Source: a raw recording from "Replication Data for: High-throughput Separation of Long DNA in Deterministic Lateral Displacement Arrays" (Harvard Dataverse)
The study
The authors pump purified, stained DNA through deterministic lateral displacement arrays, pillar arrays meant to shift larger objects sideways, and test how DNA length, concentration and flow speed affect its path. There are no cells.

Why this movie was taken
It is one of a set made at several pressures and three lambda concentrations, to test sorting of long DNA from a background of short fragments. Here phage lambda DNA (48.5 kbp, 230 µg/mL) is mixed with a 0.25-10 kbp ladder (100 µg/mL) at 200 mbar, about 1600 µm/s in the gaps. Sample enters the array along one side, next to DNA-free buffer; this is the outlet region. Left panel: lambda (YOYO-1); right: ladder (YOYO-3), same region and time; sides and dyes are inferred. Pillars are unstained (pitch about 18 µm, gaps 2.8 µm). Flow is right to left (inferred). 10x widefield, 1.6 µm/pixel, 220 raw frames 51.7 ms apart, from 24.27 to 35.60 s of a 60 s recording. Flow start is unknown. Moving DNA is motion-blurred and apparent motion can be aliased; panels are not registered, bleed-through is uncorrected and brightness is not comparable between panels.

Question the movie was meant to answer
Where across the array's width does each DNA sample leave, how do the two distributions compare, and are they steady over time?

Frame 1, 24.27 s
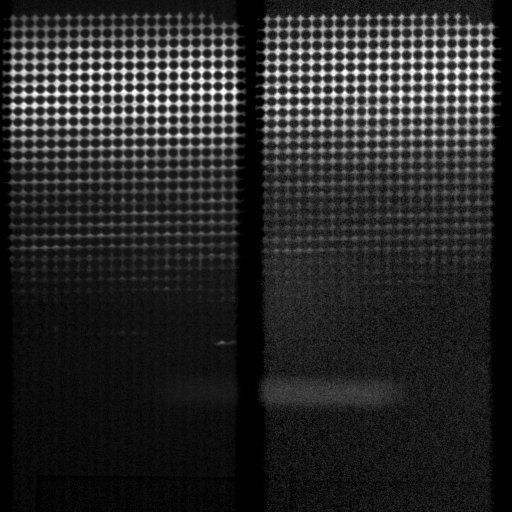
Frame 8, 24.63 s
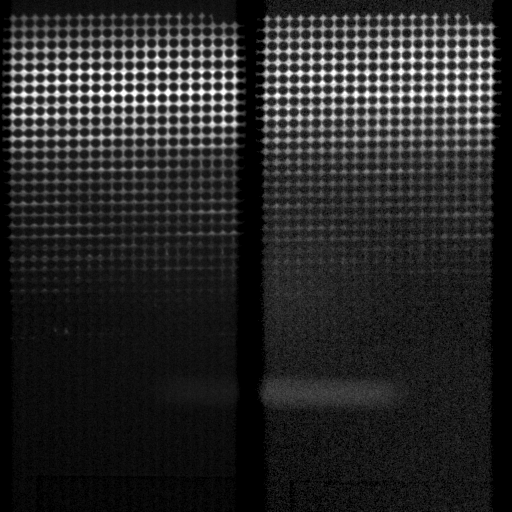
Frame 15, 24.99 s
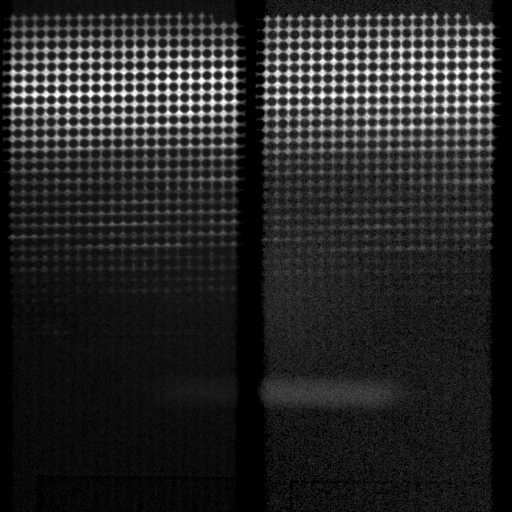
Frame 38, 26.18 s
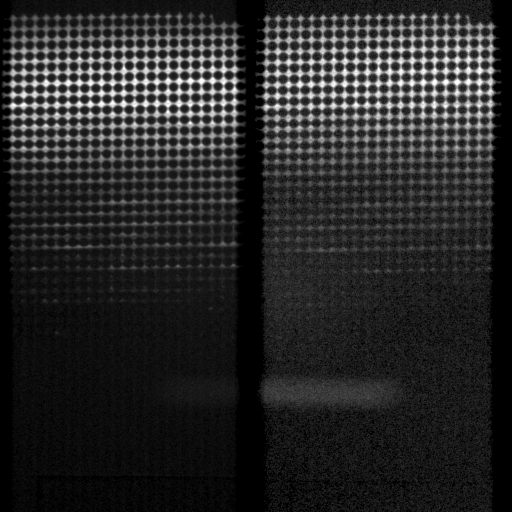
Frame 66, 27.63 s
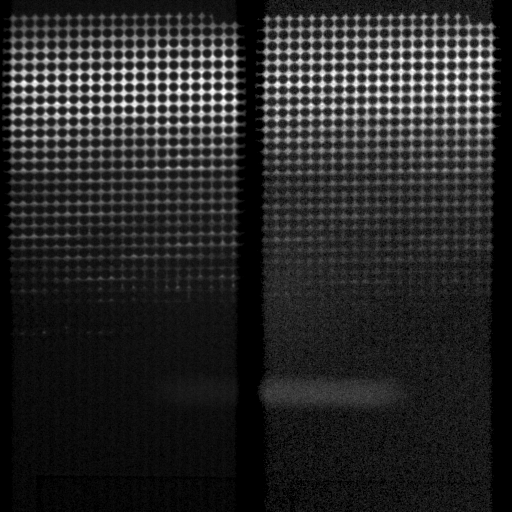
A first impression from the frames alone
Lambda transport speed is not monotonic across the array: slow dense core, fastest inner fringe, slower sparse outer lanes. The notes tracked concentration patterns at about 0.55 mm/s in the core (some compact patches about 0.7), about 0.9 mm/s in the inner fringe, about 0.6-0.8 mm/s in sparse outer rows, and about 0.2 mm/s for some isolated bodies, all within one pillar array under one pressure. A uniform Newtonian fluid would give nearly the same row speed everywhere away from the walls. Probable explanation for the core: lambda above its overlap concentration raises local viscosity, so flow is diverted to the dilute rows and the sample perturbs the field that is meant to sort it. The slower outer lanes need a second cause, such as strands dragging on pillars. If real, streamlines and the effective critical size differ between core and fringe, which would undermine a single displacement rule for concentrated DNA.

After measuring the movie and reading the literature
Crowded DNA lanes flow slower than sparse lanes
In three of three movies of concentrated DNA in a sorting pillar array, fluorescence patterns in the lanes packed with long DNA travelled about 25-40% slower than in the sparser lanes beside them; thicker liquid in the dense lanes is the likely but untested cause.

Not settled: why. No movie here has tracer beads, depth resolution or a viscosity measurement, and two tests that could have supported a viscosity cause did not.

Seen: long DNA at high concentration moves past the outlet at lane-dependent pattern speeds. Node-by-node kymographs over all 220 frames give 586 um/s in 6 dense core lanes and 933 um/s in 9 inner-fringe lanes, a ratio of 1.59. Fringe beats core in 54 of 54 lane pairs and 5 of 5 time blocks, although the zones were chosen after seeing the profile. Slower outer lanes are not established: fast and slow bodies are mixed there.

Could the data handling produce it? Undoing the display gamma leaves 1.59; both halves of the excerpt and of the view agree. Delays grow with distance, so it is not aliasing, and synthetic delays are recovered. Widefield imaging does average over depth, so lanes could differ in which streamlines the DNA occupies. The excerpt covers 11 s of 60.

The contrast appears in 3 of 3 concentrated movies, at 1.59, 1.36 and 1.33. In the two 230 ug/mL movies, the slow zone moves with the dense stream: lanes at y 191-213 are fast at 200 mbar and slow at 1000 mbar. In the single dilute movie, the measurable lanes do not show it; inner lanes are if anything faster, with weak signal, and outer lanes carry none. That is an absence of the pattern, not proof of a uniform field.

I favour viscosity contrast at about 60%: semidilute DNA resists flow more than the buffer beside it. Its reduction at higher pressure fits shear thinning, from one movie each. Against it, speed does not follow intensity within a lane over time; the fringe interval excludes the between-lane slope, while the core test lacks range. A viscosity effect shared over many pores could hide this, which is inference. At 1000 mbar the slowest lanes are not the brightest in lambda. The main rival is path sampling, since a rough estimate gives the core value for pore-averaged flow and about 1.5 times more for a mid-gap path. On-axis strips keep the contrast, but depth is unresolved. Concentration waves moving relative to the fluid also remain possible.

The source text I read gives one mean speed per run. The nearest paper I opened, from the same group, says DNA waves alter flow through higher local viscosity, without lane speeds. What remains new is the measured contrast and its shift with the dense stream. Distorted streamlines or a changed critical size are untested. Beads at matched pressure, with and without concentrated lambda, would decide.

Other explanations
PATH SAMPLING (about 25% as main cause, likely a contributor): sparse lambda rides fast central or mid-depth streamlines while dense sample fills the pore. My estimate: pore-averaged transit at a gap speed of 1600 um/s is about 570 um/s, almost the core value, and a mid-gap path about 1.5 times faster, so a Newtonian field could give both. For: that arithmetic; fringe fluctuations hug the lane line. It also explains the missing within-lane dependence. Against: one-pixel-high on-axis strips still give mostly 570-670 in the core and 900-990 in the fringe; filled rows differ among themselves at 1000 mbar. Depth is averaged by widefield imaging, so not excluded.
WAVES travelling relative to the fluid (about 10%): the paper reports instabilities at high concentration and mm/s speeds. Against: ratio steady at 1.53-1.61 in 5 blocks of the main movie. Pattern versus fluid speed is untested; the 1000 mbar ratio drifts (1.51 to 1.27).
ARRAY GEOMETRY OR WALLS (under 5% for the main contrast): same location, different relative speed in two movies; may explain the fast near-wall row and dilute inner rows.
ALIASING, BLUR, DISPLAY OR FITTING (under 2%): checks.
STRANDS DRAGGING ON PILLARS for outer lanes: compatible with slow bodies at y 300-311, but aggregates, edge lanes or transient sticking are equally possible; cannot tell.

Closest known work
Nearest: PMC10603618 (opened), same group, DNA waves in pillar arrays; says waves influence the flow by their higher local viscosity and calls for particle-tracking velocimetry. Same: DNA, pillars, proposed mechanism. Differs: stated as intuition; no lane speeds, no dense-beside-dilute DLD stream. Left as new: the lane-by-lane pattern-speed contrast and its shift with the dense stream.
PMC7366636 (passages opened): velocimetry maps local viscosity of xanthan in porous chips; viscosity heterogeneity widens the velocity distribution. Differs: heterogeneity from shear thinning, not concentration lanes.
PMC5517621 (passages opened): viscous glycerol core beside water sheath; viscosity contrast shapes the stream. Differs: open channel.
PMC5827740 (passages opened): shear-thinning or elastic medium shifts DLD critical size by about 40%. Differs: uniform medium.
PMC10893274 (passages opened): DNA waves by array geometry; no lane speeds found.
PMC12177873 (search opening only, a check, not opened): hydrodynamic chromatography with DLD effect; relevant to path sampling.

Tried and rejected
First lag estimator (linear interpolation) favoured integer lags and gave core outliers such as 368 um/s; replaced. First tilt search hit its bound for the 117 ug/mL movie; widened. First synthetic control had an indexing fault; repeated. Off-axis strips gave correlations too weak to compare streamlines. Ladder panel as an independent tracer: bleed-through; residual after regression is weak. Absolute speed/gap-speed ratios: not relied on. My first description of the dilute movie as flat was too generous: its inner rows are faster, with weak peaks. The 2000 mbar dilute movie was not opened because DNA would cross the view in under one frame.

